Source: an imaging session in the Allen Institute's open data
# Ten cells listen to a patch of motor cortex

When a few excitatory neurons fired in this patch of mouse motor cortex, almost none of the surrounding cells joined in. Most became slightly quieter. Ten cells out of 232 did the opposite: on average they answered stimulation at most of the sites tried within 200 µm of them, and they took 90% of the excitation detected. I call them listeners. They answered late, were active together at rest, peaked around reward, and fell nearly silent in the rest that followed the task. They behave like somatostatin interneurons, although no marker confirms this.

In the same session the mouse earned water with the activity of a single neuron. She succeeded on most trials, yet that neuron did not grow more active with practice. It rode on surges that the surrounding network already produced at rest, and that probably accompanied body movement.

## The circuit and the experiment

Layer 2/3 of motor cortex contains excitatory pyramidal cells, which connect to each other sparsely and weakly, and inhibitory interneurons, which connect densely with their neighbours. Whether a burst in a few pyramidal cells spreads or is quenched depends on which of these partners it brings to threshold.

Calcium signals were imaged 58 times a second, 170 µm deep in the primary motor cortex of a ten-month-old female mouse. Her neurons of the VGLUT2 (Slc17a6) lineage, which are expected to be excitatory, carried the light-gated channel ChRmine and a calcium indicator. A virus supplied a second indicator to neurons of any type. Inhibitory cells could therefore be seen, but should not have been directly excitable by light.

A laser stimulated 100 cell-sized sites, one every 0.6 s, for 92 ms each. A cell at the site responded clearly at 87 of them. This map was made twice, giving a median of 37 usable repeats per site in total. Between the maps came four minutes of rest, 18 minutes of the task and another four minutes of rest. In the task, a sound started each trial, and the activity of one chosen cell, the conditioned neuron, moved a water spout towards the mouth. The mouse had ten seconds to bring it within reach, and a lick then released the water. She was experienced: this was logged as her 23rd session.

The results concern 232 cell bodies with clear spontaneous activity. Activity is given in standard deviations (SD) of each cell's own signal, with zero at its mean during the first rest. Distances assume a scale that makes cell bodies about 13 µm wide; the recorded calibration would double them all. No pupil or body-movement record was available, and licks registered only when the spout was within reach.

## 1. Local excitation converges on ten cells

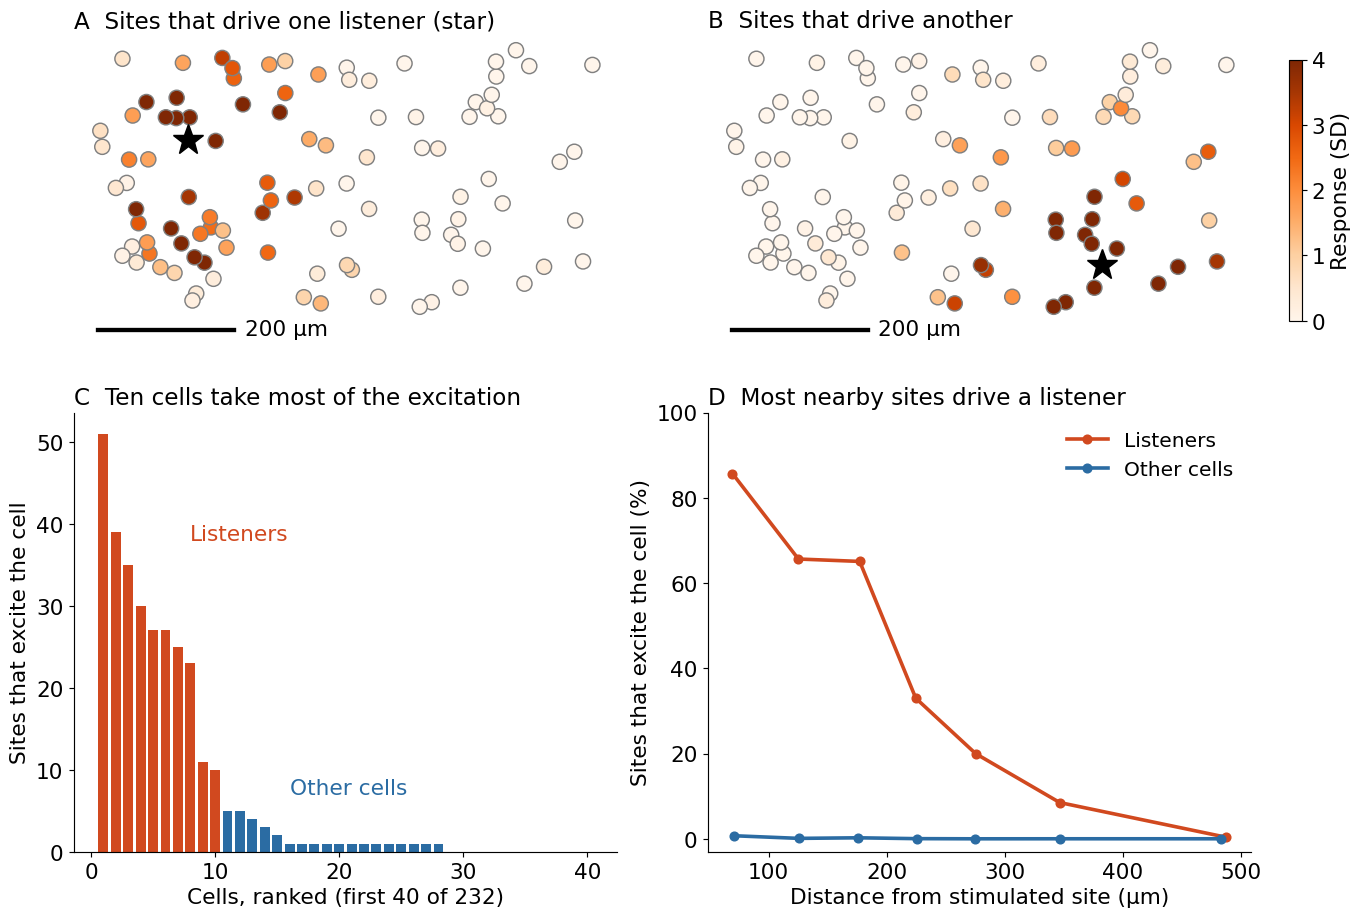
Among about 23,000 pairings of a site with a cell more than 30 µm away, 310 showed significant excitation, against a handful with the sites shuffled. Of these 310 links, 278 ended on the ten listeners. Each listener answered between 10 and 51 sites. None of the other cells answered more than five, and 204 answered none. Ten is a minimum, since three faint or irregular shapes outside the 232 also responded like listeners.

A listener responded to 86% of sites within 100 µm, 65% of those at 100–200 µm, 27% at 200–300 µm and almost none beyond 400 µm. For all other cells, the figure within 200 µm was 0.4%. The responses were substantial, with a median of 1.4 SD. The listeners' territories overlapped and covered the field, so that 94 of the 100 sites recruited at least one.

The concentration is not a product of picking the winners afterwards. The ten most responsive cells in the first map received 185 of the 192 links found in the second.

The likely mechanism is convergence. A listener seems to collect input from a large share of the excitatory cells around it, through synapses strong enough for a small group to make it fire. Other cells may well receive input too, but calcium imaging misses input that does not change firing.

## 2. Listeners answer late, as cells driven through synapses should

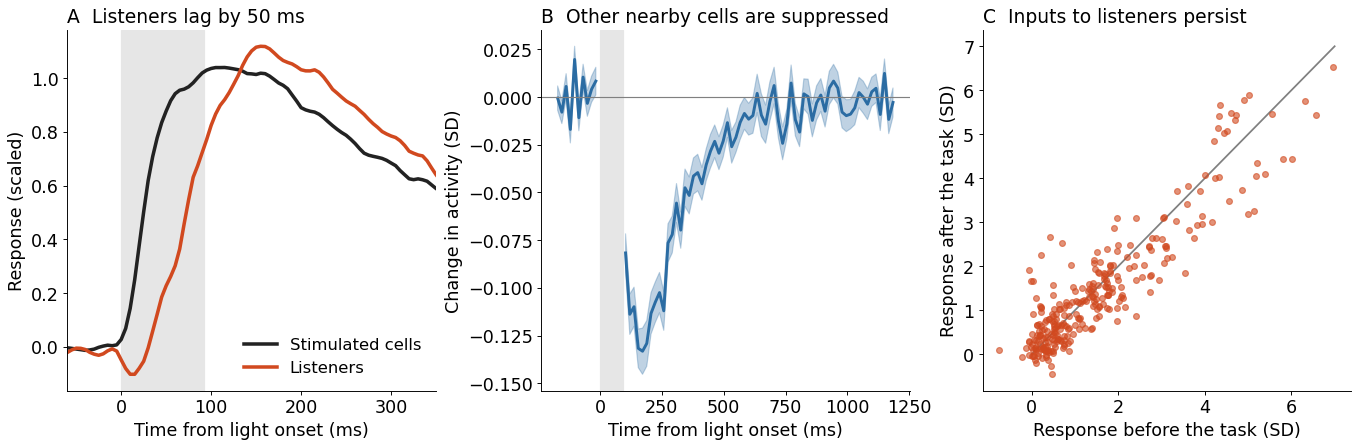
Directly stimulated cells reached half their response 25 ms after the light came on. Listeners took 75 ms, and went on rising after the light, shaded grey in the figure, had ended. The groups did not overlap: the slowest of 67 strongly driven targets took 35 ms, and the fastest listener 64 ms.

The delay argues against listeners simply being very sensitive to stray light. Three of them lay within 10 µm of a site, and even with the beam on top of them they took 59–75 ms. Two others showed fast signals for a site 13–17 µm away, which may be fluorescence spilling from the stimulated neighbour.

Other work suggests an identity. Pyramidal synapses onto somatostatin interneurons are unreliable for a single spike but strengthen greatly during a train. In living mice, one pyramidal spike can fire a parvalbumin interneuron while doing little to somatostatin or pyramidal cells (Jouhanneau and colleagues, 2018). In slices, a train in one pyramidal cell recruits somatostatin-expressing Martinotti cells, which inhibit neighbouring cells after a delay (Obermayer and colleagues, 2018). Rare cells with dense local input and a late response fit that description. The identification remains an inference, and rests mainly on the dense input, since the few other excited cells also lagged.

A link should not be read as a single synapse. All twelve sites at which the intended cell demonstrably failed to respond still drove a listener, and nearby listeners responded only moderately less than for successful sites (1.1 against 1.6 SD). At most failed sites, a neighbour within 30 µm responded instead. From one repeat to the next, the size of a target's response barely predicted the listener's (correlation 0.03). The beam probably fired a small cluster, including cells above or below the imaged plane. The percentages above describe sites, and probably overstate what one neuron can do.

## 3. Most other cells are briefly suppressed

Stimulation within 150 µm lowered activity in 185 of the 222 other cells, relative to distant stimulation, and significantly so in about half. The dip averaged 0.09 SD, was deepest about 170 ms after light onset, and was gone by roughly 0.6 s. Calcium signals decay slowly, so the inhibition itself was probably briefer. Among these cells, 293 individual pairings were significantly suppressive, against about 74 in shuffles, and only 32 were excitatory. The dip was almost the same size whether or not the glow of the surrounding tissue was subtracted.

Suppression had about the same reach as the listeners' territories. It was 0.09 SD within 100 µm, 0.07 at 100–200 µm and 0.03 at 200–300 µm. The most steadily active third of cells lost 0.15 SD, while the third with the sparsest bursts lost 0.04, probably because a cell must be firing for inhibition to show. The conditioned neuron was among the more strongly suppressed. Sixteen of the 18 sites near it pushed it down, and no site significantly excited it.

Suppression by single excitatory neurons is known from visual cortex (Chettih and Harvey, 2019). Here a candidate intermediary is visible, but the evidence that listeners deliver the inhibition is modest. Sites that drove listeners harder also suppressed other cells more (correlation −0.22, allowing for distance), but one map did not reliably predict the other in this way. Parvalbumin cells, whose single spikes are hard to see with calcium, could supply much of the inhibition unnoticed.

## 4. The task became harder, and the conditioned neuron did not keep up

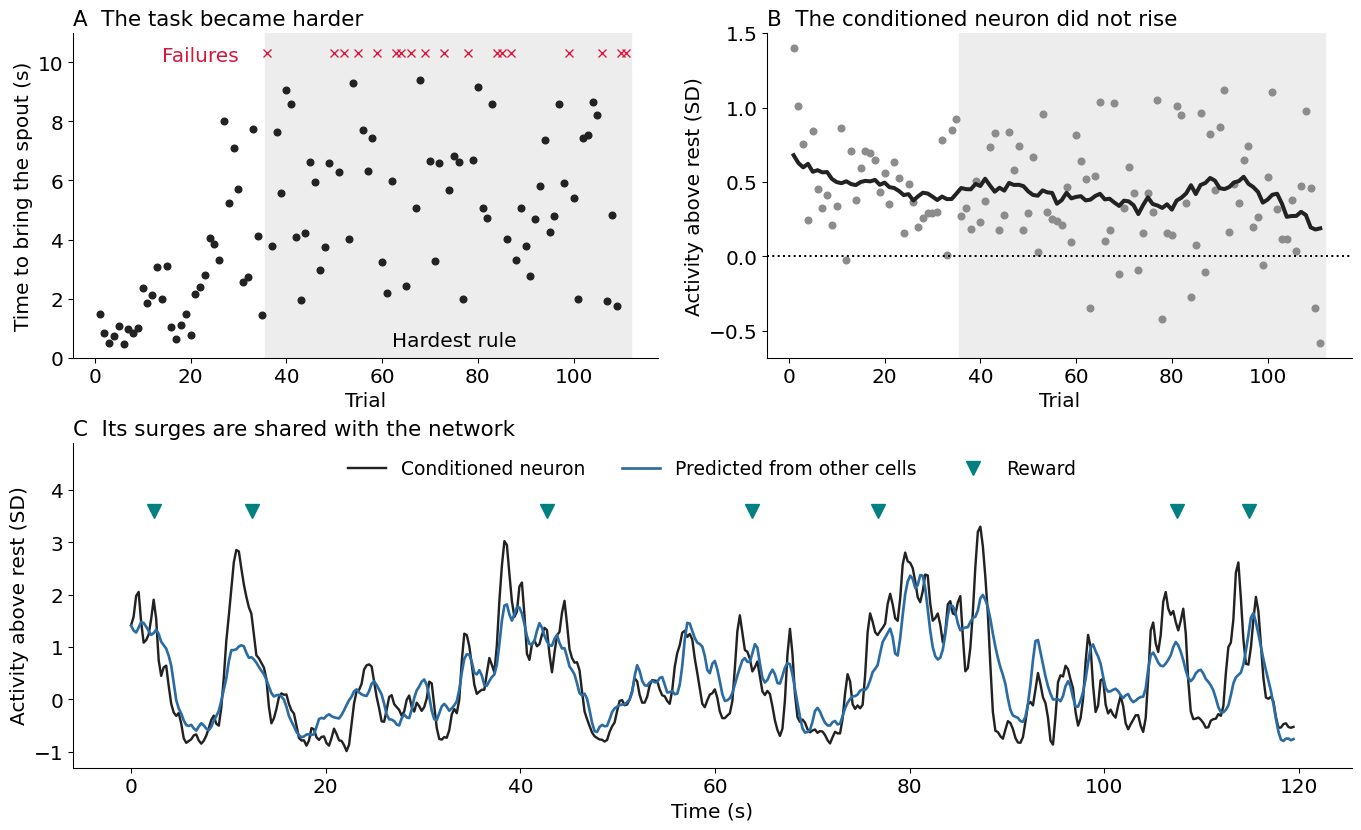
The mouse earned water on 93 of 111 trials, including all of the first 35. Yet the median time to bring the spout rose from 0.8 s in the first nine trials to 6.6 s from trial 36 onwards, counting failures as ten seconds. The main cause lay in the apparatus. The same brightness of the conditioned neuron moved the spout 17 steps a second at first and only 3 from trial 36. The rule was evidently tightened, although the records do not say so.

The neuron did engage with the task. It spent 12% of the first rest above 1 SD, 30% of the first 21 trials and 23% of the trials under the hardest rule. Replayed through that rule, its resting activity would have succeeded in 54% of attempts and its late task activity in 85% (the real figure was 78%).

But this increase was present from the first trial and did not grow. Mean activity was 0.61 SD in the first 21 trials and 0.39 under the hardest rule, where it showed no trend. The top of its range, the 95th percentile, stayed put at 1.93 and 1.96 SD. In replay, its early activity passed the hardest rule every time.

One measure does look like learning, and the experimenter's note on the session reads "nice learning". Activity just before the spout arrived rose from 1.0 to 1.4 SD. However, a harder rule selects larger surges, and late activity replayed through the easy rule gives only 0.3 SD. The reverse test leaves a gap: under the hardest rule, from random starting points, early activity gives 0.9 and late activity 1.1, and the gap widens from the true trial starts. The mouse may have learned to bunch or time the activity, without increasing it overall.

Across many sessions of a similar task, conditioned neurons typically increase their activity within tens of trials, and more than their neighbours do (Daie and colleagues, 2026 preprint). This session departs from that average, perhaps because a strategy the mouse already had was good enough.

## 5. The conditioned neuron rides a pattern that existed before the task

The neuron's surges were shared. Forty-five other cells correlated with it above 0.3 during the task. They were scattered up to 600 µm away and were no closer to it than cells in general.

A weighted sum of the other cells, fitted only on the rest before the task, predicted the conditioned neuron throughout the task. The correlation was 0.64, whereas time-shifted controls rarely exceeded 0.08. The sum also predicted most of the neuron's rise above rest, 0.35 of 0.42 SD. The neuron did not break free with practice: the correlation was 0.51 early and 0.60 late. Its rise from rest to task ranked only 68th among the 232 cells. Around reward, 121 cells were significantly more active than usual and 38 less, whereas the start of a trial changed few.

The brain itself seems to have moved during the surges. Image shake, the rapid flicker shared by patches outside the active cells, was about 1.5 times stronger during surges than between them, even at rest with the spout still. It built up before reward and then dropped abruptly. Inactive patches alone predicted the neuron with a correlation of up to 0.55. Motion is unlikely to explain all the sharing, because other cells still predicted it at 0.4–0.6 once those signals were removed.

The mouse therefore seems to have moved the spout by entering a widespread network state more often, rather than by singling out one cell. That state probably involved a body movement, which could even have been licking at a spout still out of reach. Because local stimulation suppressed the conditioned neuron, my guess is that its surges are driven from outside this patch.

## 6. Listeners act as one group and rise late in the approach to reward

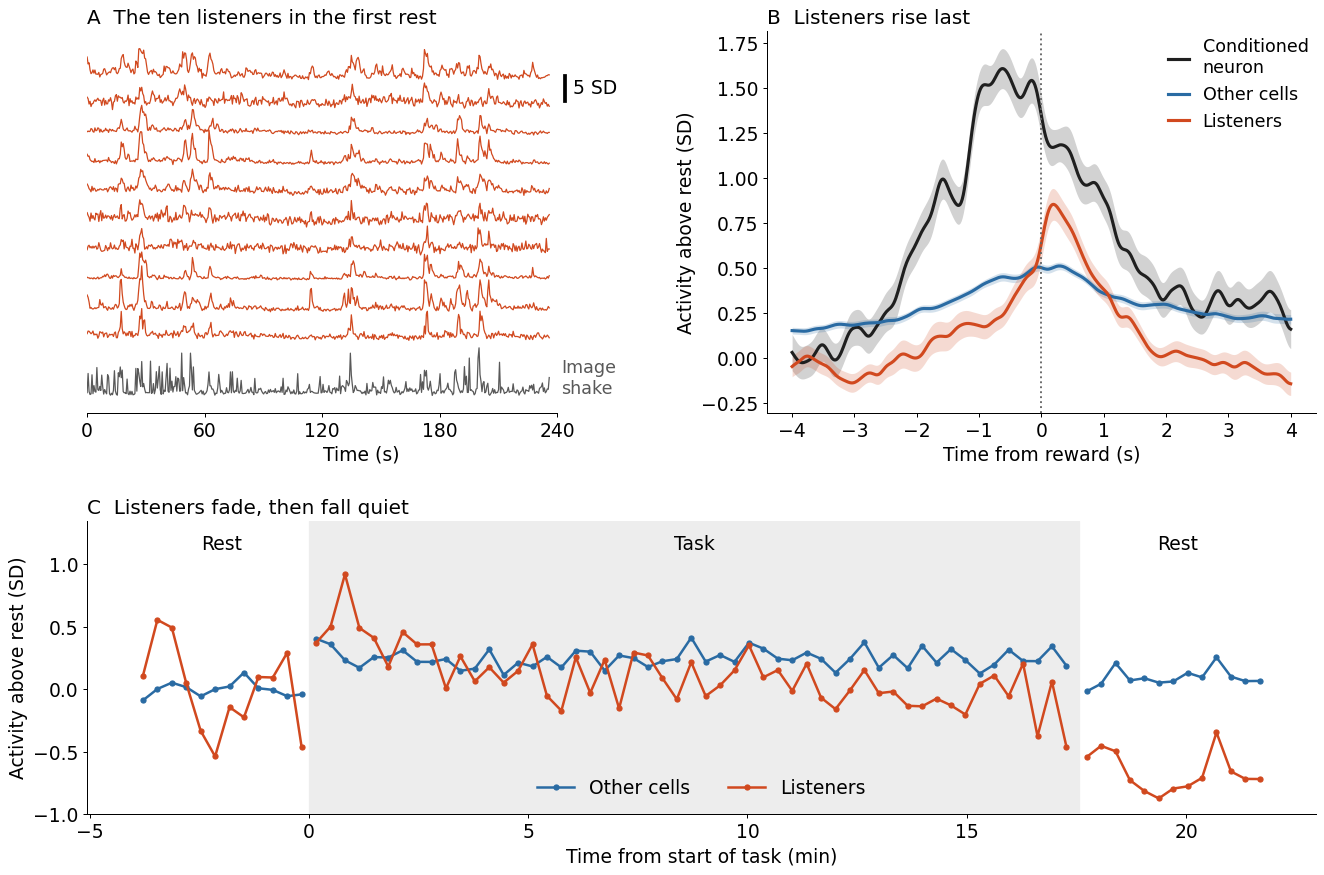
The listeners were identified purely by their response to light, yet they also stood out with the laser off. In the first rest their median correlation with each other was 0.53, compared with 0.02 among other cells and 0.04 among cells of matched signal quality. Pairs more than 300 µm apart still reached 0.46. The correlation survived removal of the average population and background signals (0.52), and fell to 0.37 without the fluctuations shared with inactive patches. Listeners were less synchronised in the task (0.32) and the second rest (0.17). Their cell bodies were about a fifth larger in area than the others.

Distant listeners share few of the local inputs mapped here, so their synchrony needs a wider source. Their bursts at rest tended to coincide with image shake and with the conditioned neuron's surges. Field-wide excitation or a neuromodulator released during movement could recruit them together, perhaps helped by electrical coupling.

In the task, nine of the ten were significantly active around reward, and the group rose by 0.54 SD. The conditioned neuron peaked about 0.6 s before reward, as the task requires. The general population was halfway up more than a second before reward, and the listeners only 0.3 s before it. They peaked about 0.2 s after reward, no later than the population. Timings relative to reward are uncertain by about a quarter of a second, but the order of the cells is not.

Water, licking and the end of the shaking arrived together, so the trigger is unknown. Listeners barely responded to licks at other times, but those were mostly one or two touches, against about eight at reward. They also tended to rise when failed trials timed out, although not clearly above their task average. In the first rest they did not trail the conditioned neuron, so their lateness probably reflects events at the end of a trial rather than slow synapses.

## 7. Listeners fade during the task and fall quiet after it

Listener activity fell from 0.48 SD in the first 21 trials to −0.07 SD near the end, and nine of the ten declined. Other cells held steady on average, at 0.27 and 0.24 SD. The decline also appeared between rewards, so it did not merely reflect rewards becoming rarer.

In the last two trials the conditioned neuron and the listeners dropped well below their resting levels, and the spout barely moved. The quiet persisted through the following rest. The variance of the listeners' calcium fluctuations fell to 9% of its value in the first rest, while other cells kept 75%. The conditioned neuron was above 1 SD for only 2% of the time.

Bleaching or loss of focus is unlikely, because minutes later the laser drove the listeners as well as before, and their ongoing activity largely returned. A change of state fits better. Image shake halved from the task to the second rest, and a shorter spell of stillness and quiet had already occurred in the first. Acetylcholine depolarises Martinotti cells and strengthens the inhibition they relay (Obermayer and colleagues, 2018). Falling arousal in a still, sated mouse could thus silence these cells preferentially. Without a pupil record, that is a guess.

## 8. The map outlasts the task

The listeners' responses to stimulation hardly changed. Across 289 pairings within 200 µm, responses before and after the task correlated at 0.91, as the second figure shows. Their mean size was 96% of the original, while the directly stimulated cells kept 85%. The two half-maps on either side of the task agreed as closely as the two halves of the first map, both at 0.95.

Suppression was also steady, at 0.08 SD before and 0.07 after. Nearby sites lowered the conditioned neuron by 0.18 SD both times, though a change of up to half that amount could have been missed. Nine listeners stayed within a quarter of their starting response. The tenth more than doubled, but only about ten minutes into the second map, so the task is an unlikely cause.

Daie and colleagues found learning-related changes in connectivity by stimulating groups of ten neurons on successive days and pooling sessions. Weak changes of that kind could easily escape notice here, and the conditioned neuron's own outputs were never tested.

## What this patch of cortex appears to do

In one mouse on one day, a small burst of excitatory firing did not visibly spread through layer 2/3. It was collected by about 4% of the active cells and was followed by brief suppression over some 200 µm. That arrangement was much the same before and after the task. The activity that earned water was of a different kind: broad, already present at rest and probably tied to movement. The main open questions are whether the listeners really are somatostatin cells, and whether silencing them would let local bursts spread.

